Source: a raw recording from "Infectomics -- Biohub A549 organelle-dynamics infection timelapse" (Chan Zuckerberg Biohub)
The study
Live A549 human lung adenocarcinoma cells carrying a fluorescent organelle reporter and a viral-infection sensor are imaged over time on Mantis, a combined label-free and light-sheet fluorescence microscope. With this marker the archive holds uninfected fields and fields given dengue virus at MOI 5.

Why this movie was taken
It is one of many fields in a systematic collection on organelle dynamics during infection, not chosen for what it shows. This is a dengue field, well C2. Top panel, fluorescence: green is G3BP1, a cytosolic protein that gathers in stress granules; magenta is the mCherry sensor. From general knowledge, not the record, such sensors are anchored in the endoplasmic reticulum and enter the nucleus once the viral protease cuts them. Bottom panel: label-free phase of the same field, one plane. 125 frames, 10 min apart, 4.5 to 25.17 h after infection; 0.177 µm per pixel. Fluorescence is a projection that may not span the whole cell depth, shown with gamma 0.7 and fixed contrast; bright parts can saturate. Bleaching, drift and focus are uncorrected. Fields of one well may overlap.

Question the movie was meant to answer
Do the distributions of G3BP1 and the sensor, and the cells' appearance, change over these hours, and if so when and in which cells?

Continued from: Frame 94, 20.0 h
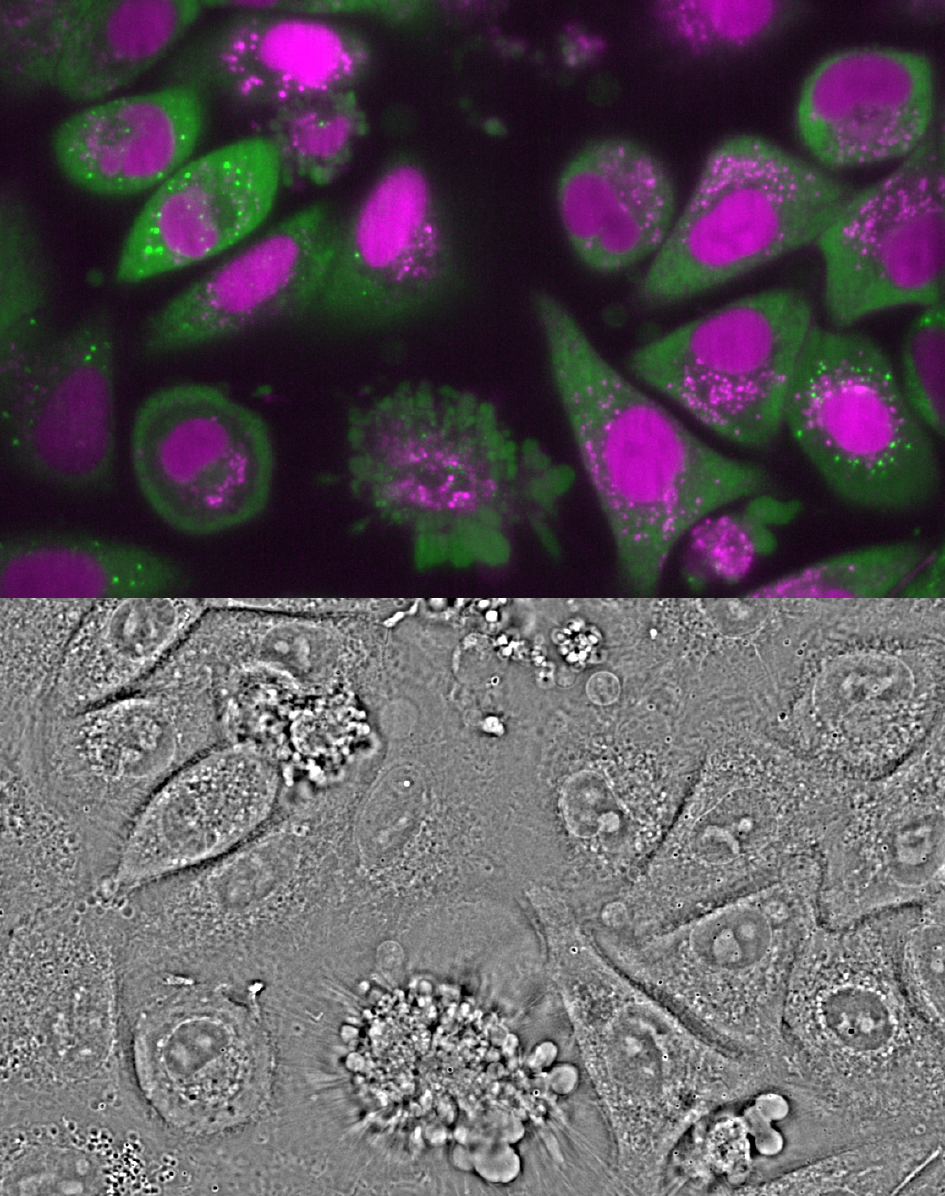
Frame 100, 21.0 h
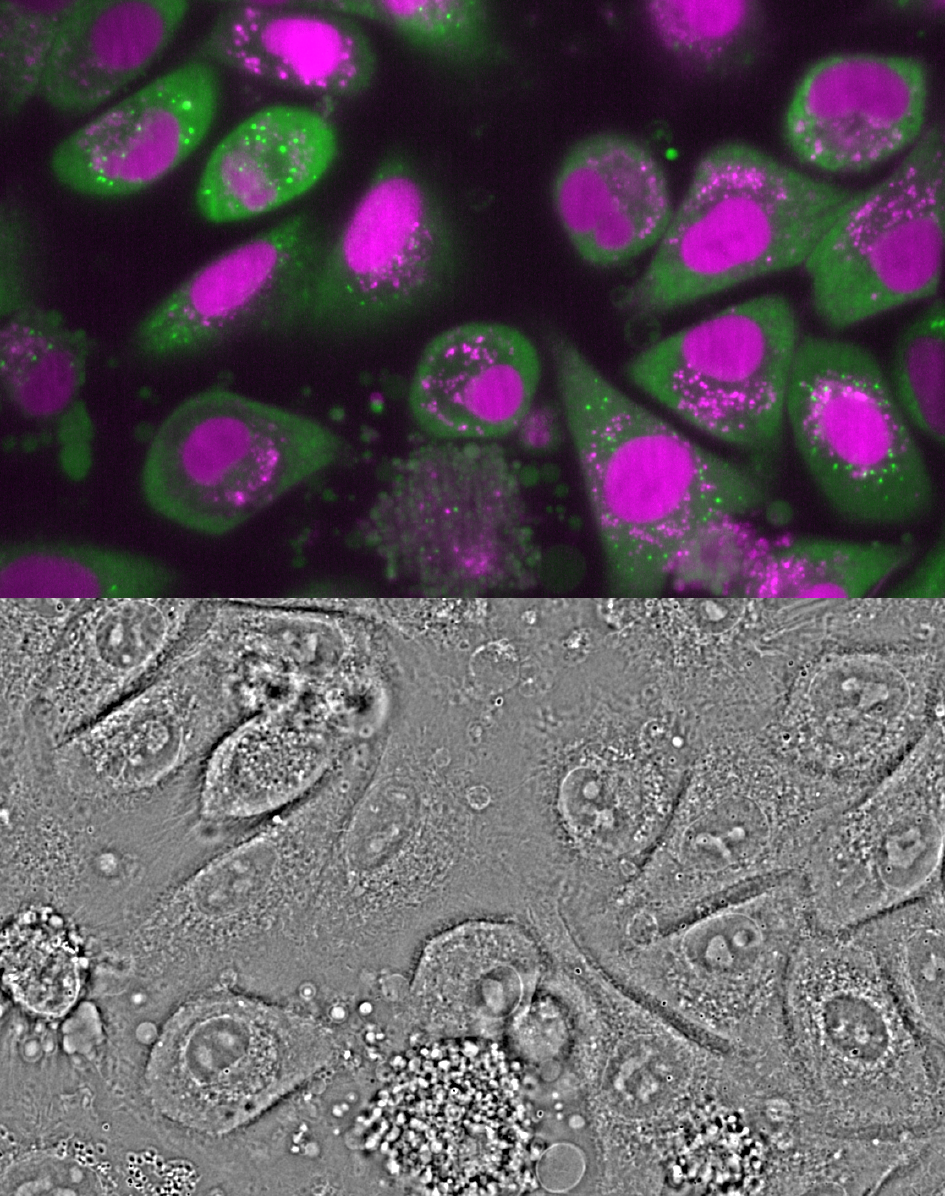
Death reaches the left-edge cell, which carried G3BP1 granules for about six hours and still has some at 20.8 h, then collapses into blebs by 21.0 h. Its nucleus was dim but had doubled over its own start and clearly exceeded its weakly labelled cytoplasm, so low sensor expression may hide cleavage. The puncta-packed cell's remains break into finer bodies and lose G3BP1 and sensor, probably through late membrane leakage, though rising out of the sampled height would also dim them.

Within ten minutes of that cell's collapse, its tapering, mCherry-bright neighbour condenses G3BP1 into many granules, at 20.2 h, and keeps them.

A rounded cell appears above these remains at 20.3 h and flattens by 20.8-21.0 h with an mCherry-filled nucleus and puncta around a cavity. It probably came from above, where out-of-focus rounded bodies had sat over the puncta-packed cell for hours; it is alive, and its sensor history is unknown.

The right-hand central daughter now gains fine granules, following its left-hand sister, whose own become distinct again. The upper-right spindle-shaped cell stays smooth. The granule-rich upper-left cell abruptly shortens without blebbing. The lower-left cell re-spreads, still granule-free.

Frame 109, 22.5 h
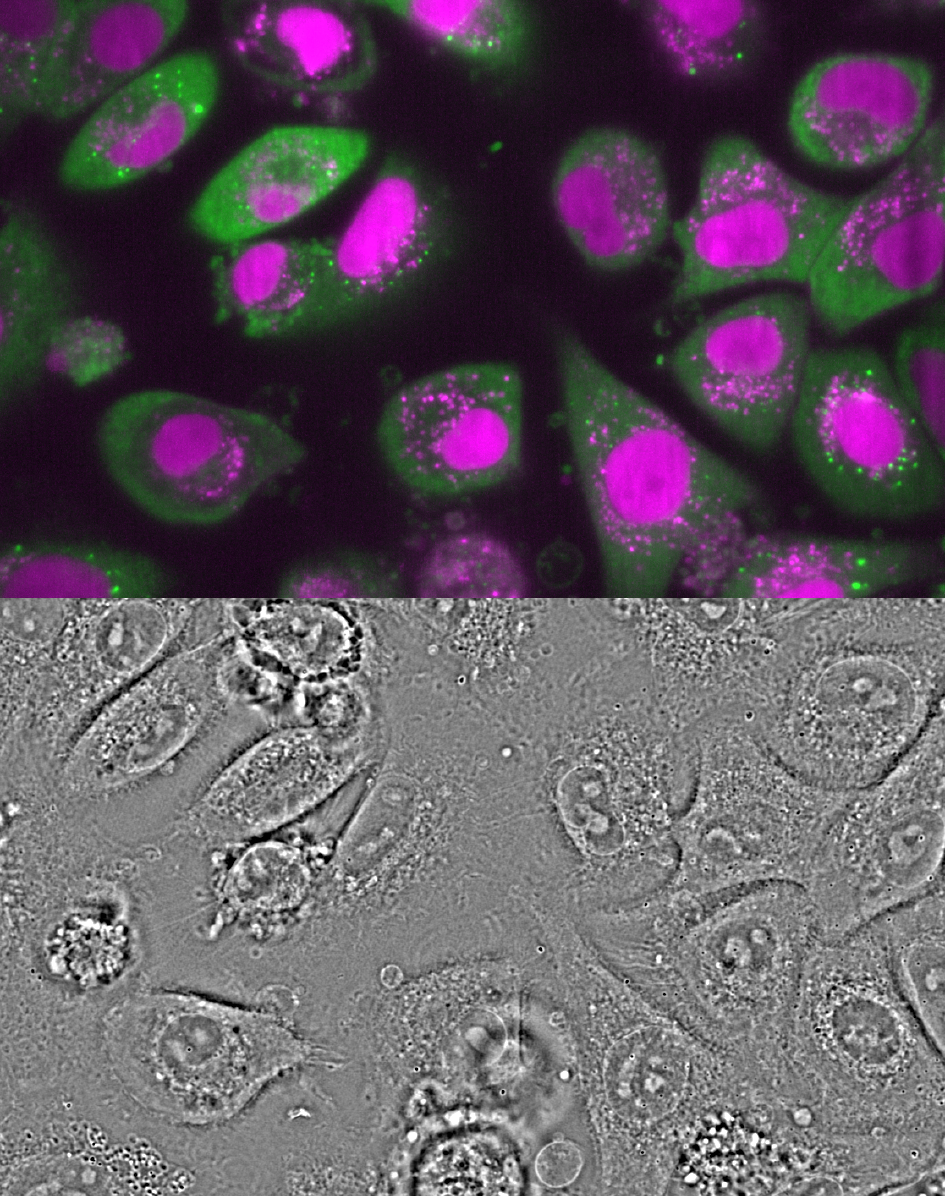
Stress granules again dissolve before a cell dies, this time in the left-hand central daughter. Its fine G3BP1 granules fade from about 21.5 h and its cytoplasm is nearly smooth by 22.0-22.2 h; by 22.5 h it has contracted and blebs. Its shrunken nucleus still holds mCherry, so the envelope has probably not failed yet. With the puncta-packed cell and the first upper-left cell to die, that makes three clear cases of nuclear sensor, granules, dissolution, then collapse. Dissolution could mean translation restarting, or loss of the conditions or scaffold that hold granules together.

It need not mean imminent death: the granule-rich upper-left cell loses its large granules progressively, its diffuse G3BP1 recovers, and it elongates intact. The tapering cell's granules also thin while it stays spread. The narrower upper-left sister keeps a few, and the lower-right responder and right-hand central daughter keep many, which argues against a focus shift. The cell at the top edge toward the right, granular since about 20.7 h, keeps its own too.

The newly settled cell spreads granule-free while its nuclear mCherry brightens, perhaps through cleavage or simply flattening into the sampled height. The bright-nucleus cell at the top edge shows a hollowed cytoplasm and sharply ringed phase outline, possibly early vacuolation or retraction.

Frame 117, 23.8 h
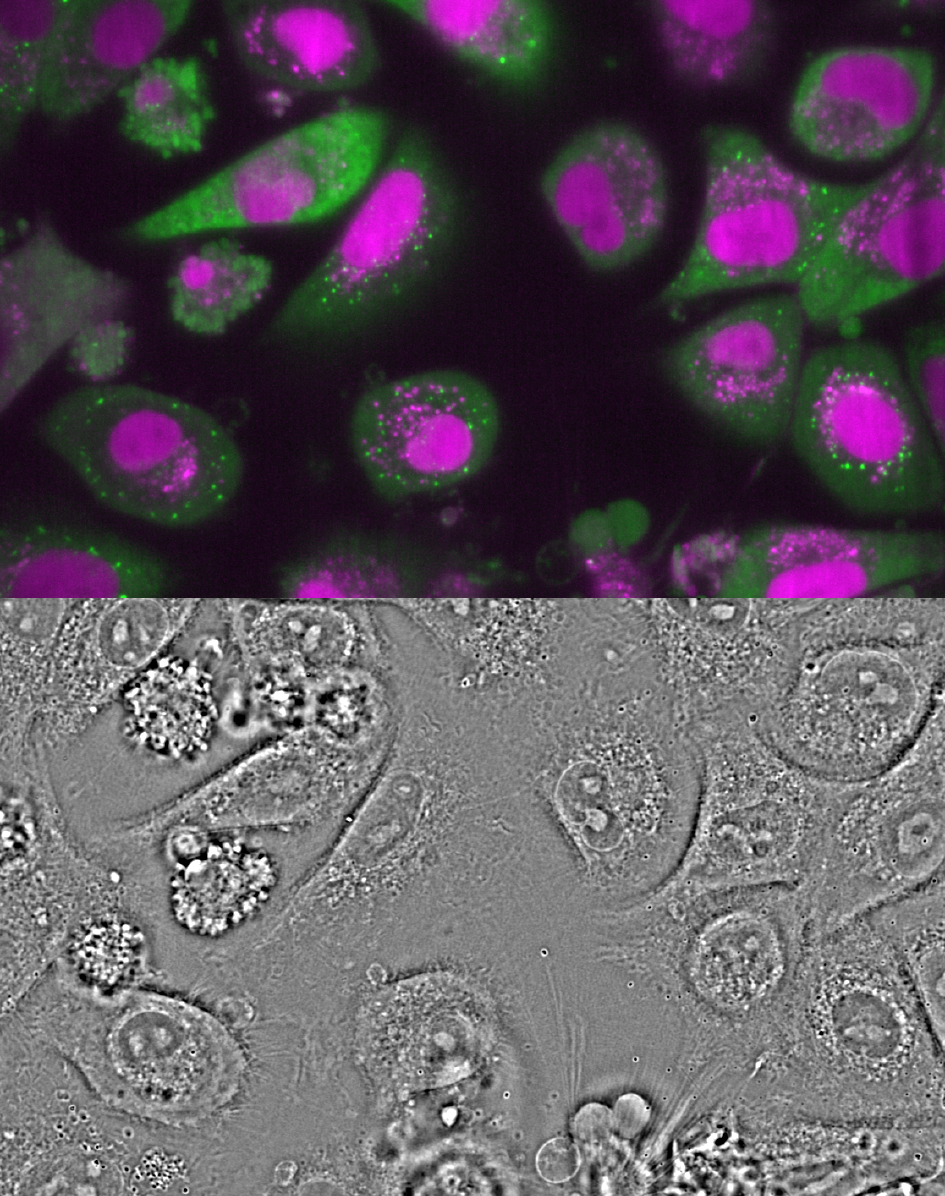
Stress granules spread to new cells while death continues. The newly settled cell, long mCherry-bright, gains discrete G3BP1 granules from about 23.0-23.2 h, repeating the nuclear-sensor-then-granules order. The lower-left cell, granule-free until now, follows by 23.8 h, and the upper-right spindle-shaped cell regains them, suggesting that stalled translation is reaching slower responders.

The narrower upper-left sister still carries a few granules at 23.2-23.3 h but is a blebbing mass by 23.5 h, so complete dissolution is not a required step toward death. The large tapering cell beside the settled one goes from spread to collapsed within ten minutes by 23.8 h, leaving retraction fibres and smooth, G3BP1-filled blebs; the many granules it formed at 20.2 h had mostly faded over the previous three hours. The granules of the cell at the top edge toward the right also fade by about 23.5 h.

The dying left-hand central daughter keeps mCherry in rounded nuclear bodies throughout, with part of the signal lost by 23.8 h, probably through membrane leakage. Its sister survives with more granules. The top-edge bright cell refills and flattens, so its hollowing at 22.5 h was reversible retraction rather than the start of death.

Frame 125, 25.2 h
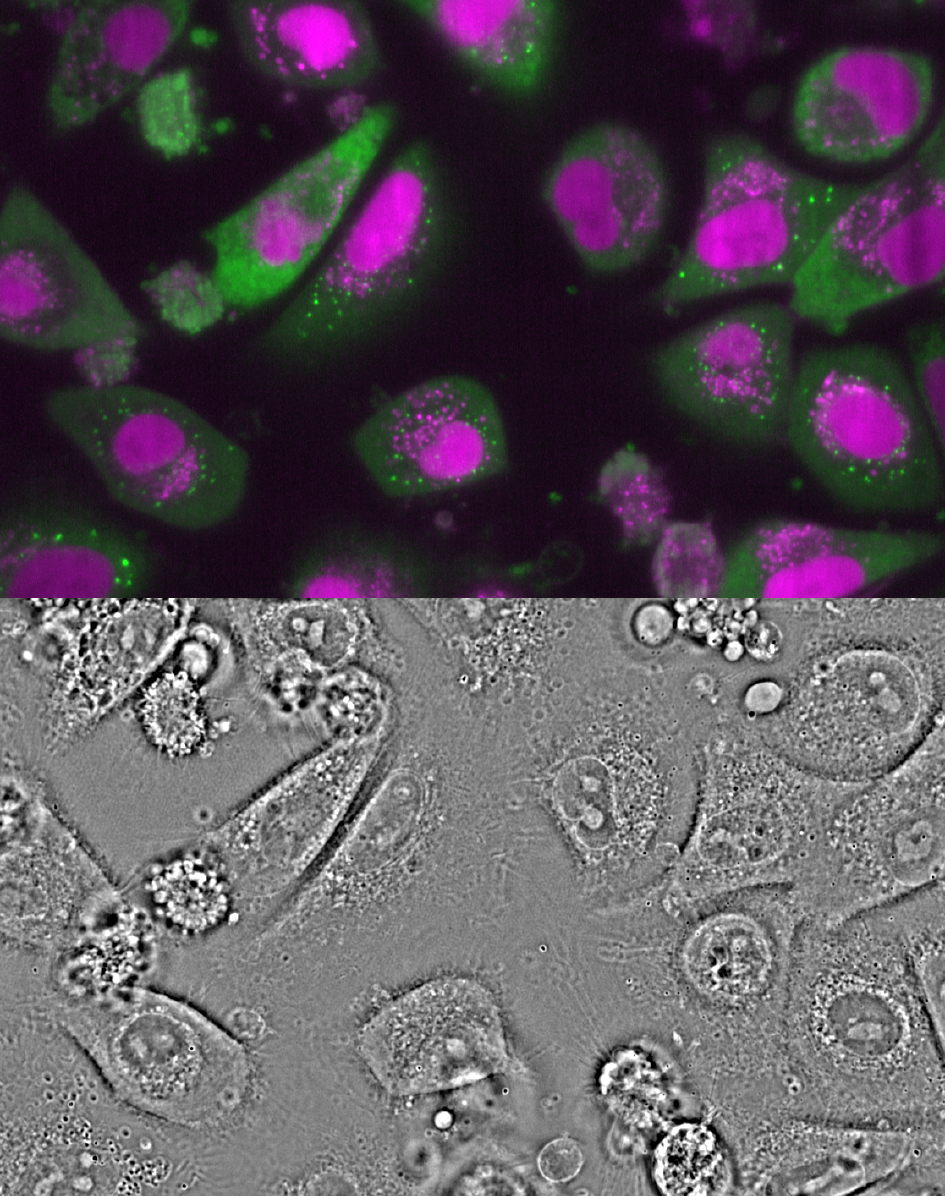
The surviving cells mostly hold a steady stress response while another cell dies. The mCherry-bearing cell at the top edge toward the right, granular from 20.7 h but almost smooth since about 23.5 h, collapses into blebs by 24.3 h, another death after granules fade. In the dying cell beside the elongated upper-left one, a compact mCherry-filled nuclear remnant persists until about 25.0 h, then disappears, probably as envelopes and membranes leak. The tapering cell's remains shrink and lose their smooth G3BP1-filled blebs.

The right-hand central daughter, settled cell, lower-left cell and lower-right responder keep granules around intact nuclei, and the responder's left neighbour gains clearer ones. The elongated upper-left cell withdraws its tail, but its G3BP1 stays diffuse, so its granule loss still looks like recovery. A smooth cell that spread in at the left edge after the original one died rounds from 24.0 h, mixes mCherry through its cytoplasm, then re-spreads with an mCherry-filled nucleus by about 24.8 h, probably a late mitosis with its sister out of view.

Two mCherry-bright cells on the right, including the kidney-shaped-nucleus cell, remain granule-free. Nuclei in three uninfected fields of the same experiment stayed dark to 25 h, with rare late granules and blebbing, so dengue is the likely but not directly proven cause.

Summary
These A549 cells began with G3BP1 smooth in the cytoplasm and most sensor outside the nucleus, and several divided between about 4.5 and 11.2 h. Mitosis mixed soluble sensor with cytoplasm and daughters reimported it, but uninfected daughters regained only dim nuclei. From about 7-8 h three interphase nuclei brightened without dividing (central, upper elongated and lower-right cells), and most others followed from about 11-13 h, including the puncta-packed cell's, as expected if dengue protease releases sensor from the ER. G3BP1 then condensed into granules cell by cell: the lower-right responder by 14.3-14.8 h, the left-edge cell at 14.8 h, an upper-left cell at 15.0 h, the puncta-packed cell at 16.0 h, the tapering cell at 20.2 h, others up to 25.2 h. Stalled translation, perhaps through PKR, is the likely cause. From 17.3 h ten cells collapsed into blebs, often within ten minutes, suggesting apoptosis. By 25.2 h most survivors were attached with mCherry-bright nuclei and many held granules, while one had lost its granules and recovered diffuse G3BP1.

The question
Yes: all three readouts change. Every interphase nucleus followed to 20 h at least doubled its mCherry, some rising about tenfold (compare 4.5, 10.8 and 16.7 h); granules appear from 14.2 h (clear at 16.7 and 20.3 h) and reach slower cells by 23.8-25.2 h; blebbing death runs from 17.3 h (20.0 and 25.2 h). Sensor entry preceded granules in the lower-right, puncta-packed, tapering and central daughter cells. The left-edge cell's nucleus was dim but had also risen, and the kidney-shaped-nucleus cell stayed granule-free. In three uninfected fields nuclei stayed dark to 25 h, even after division, with one cell clearly forming granules and a few blebbing deaths late. Dengue is therefore the likely cause, although no viral product is imaged here. Sampled height shifted at 16.8 h and mCherry stepped up at 16.5 h in uninfected fields too; the 24.2 h fluorescence is scrambled.

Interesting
1. Granules faded before collapse in five cells (the first upper-left cell to die, puncta-packed, left-hand central daughter, tapering, and the cell at the top edge toward the right), yet the elongated upper-left cell lost its granules and survived, and the left-edge and another upper-left cell died still holding some. The puncta-packed cell formed and lost granules twice. Dissolution could mean translation restart, or G3BP1 disassembly before death; sporadic, oscillating granules have been described in dengue-infected Huh7 cells (PMC5225315). The fading is fairly sure, its meaning unsure. Test with puromycin labelling and a caspase reporter, imaged through full depth.

2. The central sisters inherited similar nuclear sensor but diverged: the left formed granules first and died at 22.5 h, the right followed and survived with granules. Unequal inheritance of viral RNA or stress proteins could explain this, as could chance. The divergence is clear, the cause a guess. Test by tracking many sister pairs, then staining viral RNA and phospho-eIF2α.

3. All ten dying cells had earlier shown granules, speckles or at least small foci, while two cells with clear nuclear sensor never formed granules and survived. Death may follow a stress stage, or both may simply track viral load. Moderately sure, from few cells. In A549 cells dengue triggers PKR-dependent eIF2α phosphorylation, peaking near 24 h (PMC10653888), but in Huh7 cells it suppresses granules (PMC5225315). Test with NS3 or double-stranded RNA staining and G3BP1/2 or PKR knockouts.

